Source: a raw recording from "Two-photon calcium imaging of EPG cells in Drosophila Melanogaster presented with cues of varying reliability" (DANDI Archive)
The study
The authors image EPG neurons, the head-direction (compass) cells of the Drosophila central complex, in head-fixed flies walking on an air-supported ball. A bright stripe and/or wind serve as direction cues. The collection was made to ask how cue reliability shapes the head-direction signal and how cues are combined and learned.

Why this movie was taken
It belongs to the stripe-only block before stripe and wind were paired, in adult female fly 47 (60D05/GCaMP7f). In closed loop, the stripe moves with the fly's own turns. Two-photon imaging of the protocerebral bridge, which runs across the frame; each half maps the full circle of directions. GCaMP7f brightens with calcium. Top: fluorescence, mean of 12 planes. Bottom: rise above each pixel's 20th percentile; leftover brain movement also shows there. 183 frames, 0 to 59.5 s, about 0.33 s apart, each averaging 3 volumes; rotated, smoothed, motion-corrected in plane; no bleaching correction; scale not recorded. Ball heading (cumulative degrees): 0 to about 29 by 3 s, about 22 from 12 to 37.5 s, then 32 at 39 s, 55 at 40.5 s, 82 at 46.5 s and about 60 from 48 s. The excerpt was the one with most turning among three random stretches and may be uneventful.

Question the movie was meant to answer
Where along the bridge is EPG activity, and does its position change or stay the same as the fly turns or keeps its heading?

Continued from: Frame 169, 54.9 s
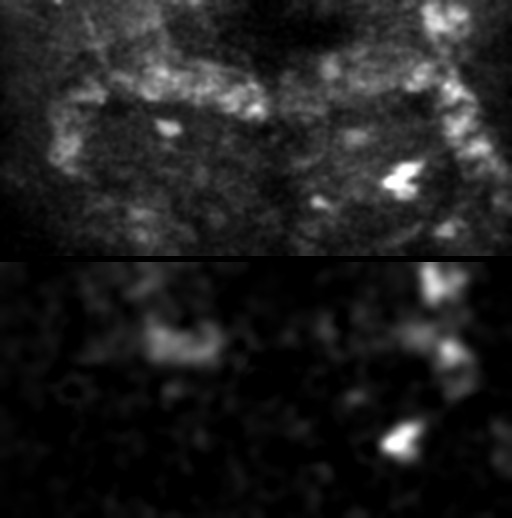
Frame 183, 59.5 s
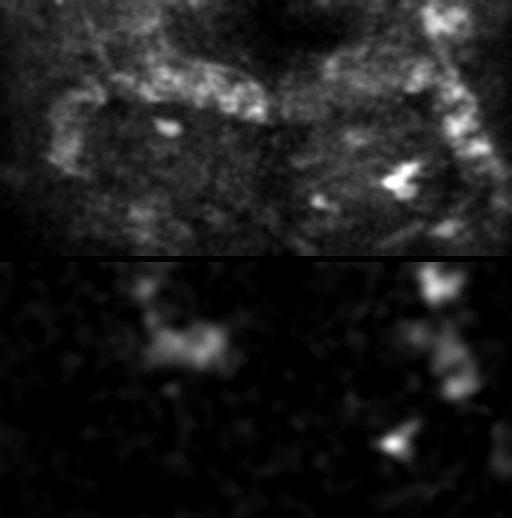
The EPG bump keeps wandering within about a glomerulus while the ball stays near 60°, and it ends close to where it was at 53 s. Both copies remain weak, in the first half's middle glomeruli and in the opposite half at the bend and its outer neighbour. The outer neighbour brightens at 55.6 s and fades by 56.6 s as calcium appears inward of the bend, so the bump edges a little further forward. It then slips back by about 30 to 35°, and by 59.5 s the neighbour slightly leads the bend and the first half's weight leans toward its inner end. The two halves agree on both movements. Stripe input may be correcting the bump, but a small turn or ring noise would look the same.

The first outer tip stays quiet, so the old heading has not returned. The bump ends more than two glomeruli (about 100°) beyond its straddle of the wrap point, for a lasting ball change of only 38°, from 22° to 60°. The compass has kept the direction of the net turn, but has moved more than twice as far as the ball.

The structure below dims without a matching loss in the bridge, so a small depth shift may affect brightness.

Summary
EPG neurons carry the fly's compass as one bump of activity, copied in each half of the bridge. In other work, ring excitation and inhibition maintain the bump, PEN neurons shift it during turns (PMC5440168), and ring neurons tie it to visual cues. Here GCaMP7f reports two matched bumps. They start at the first outer tip and the opposite inner glomeruli, and shift forward by about 60° at 2 s. Until 37.6 s they wander about the point where the circle wraps, sliding back by about 50° near 17 s, creeping forward again by 28 s, and nearly vanishing at 34.3 s. From 38.6 to 45.8 s activity jumps between an old and an advanced heading, sometimes within one frame. It then advances as a strong peak (45.8 to 47.1 s) and retreats by 47.7 s as the ball turns back. Afterwards it weakens, holds, then wanders by up to a glomerulus, ending more than two glomeruli beyond its 37 s position. PEN input probably drives the turn-linked shifts, but PEN neurons were not imaged.

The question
EPG activity lies near the wrap point at 0.0 and 20.6 s, and in the first half's inner-to-middle glomeruli with the opposite outer glomeruli at 40.5, 45.8 and 59.5 s. Its position changes in both halves together. The lasting changes have the sign of the ball's turns, forward at 2.3 and 46.4 s and back at 47.7 s, so the bump broadly follows turning. It does not follow degree for degree: over the clip the bump moves about 2.2° for each degree of ball. The same fly's stripe clip after pairing gives a similar excess, whereas another fly's stripe clip, with two full turns, gives about 1, so the excess is not a general property of the measurement. While the ball holds near 22° (12 to 37.5 s) the bump stays only within little more than a glomerulus, and it wanders by up to a glomerulus near 60°. It also jumps back at 39.2 and 41.2 s without a sampled back-turn, and steps forward at 8.5 s against a small one. Ball headings every 1.5 s may miss brief turns, and the stripe's own contribution cannot be isolated.

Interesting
1. From 38.6 to 45.8 s, activity exchanges between two headings two to three glomeruli apart, with both active at 40.9 and 43.5 s. The ring may hold an old heading against new input and then switch instead of sliding. The exchange is fairly sure, because both halves agree and structures outside the bridge barely change; its cause is not, since brief turns could contribute. Frame-by-frame ball heading and single-volume imaging would test this; comparing darkness, stripe and dimmed stripe would show whether the cue favours one heading.

2. Bump strength is high near the early turn (0 to 3 s) and the later turns (39.2 to 47.1 s) and low during steady heading (34.3 and 57 s). Locomotor drive may set its gain, as other work suggests. I am only moderately sure: the link is clear in this clip but weak in the same fly's other stripe clip. The first large jump, at 38.6 s, starts from one of the weakest bumps, so low strength may also make the compass less stable. Regressing amplitude and jump size on forward and turning speed, with a calcium-insensitive marker to correct for depth, would test both.

3. A labelled structure below the opposite half brightens by about a quarter from 41 s and fades partly by 59.5 s; another above the bend brightens from 49 s. The lower one shares fast fluctuations with the nearby outer glomeruli, so it may be an active EPG neurite. The upper one does not, so a slow depth shift is likelier there. I am unsure of both. Single-plane imaging with that marker and anatomical tracing would distinguish them.

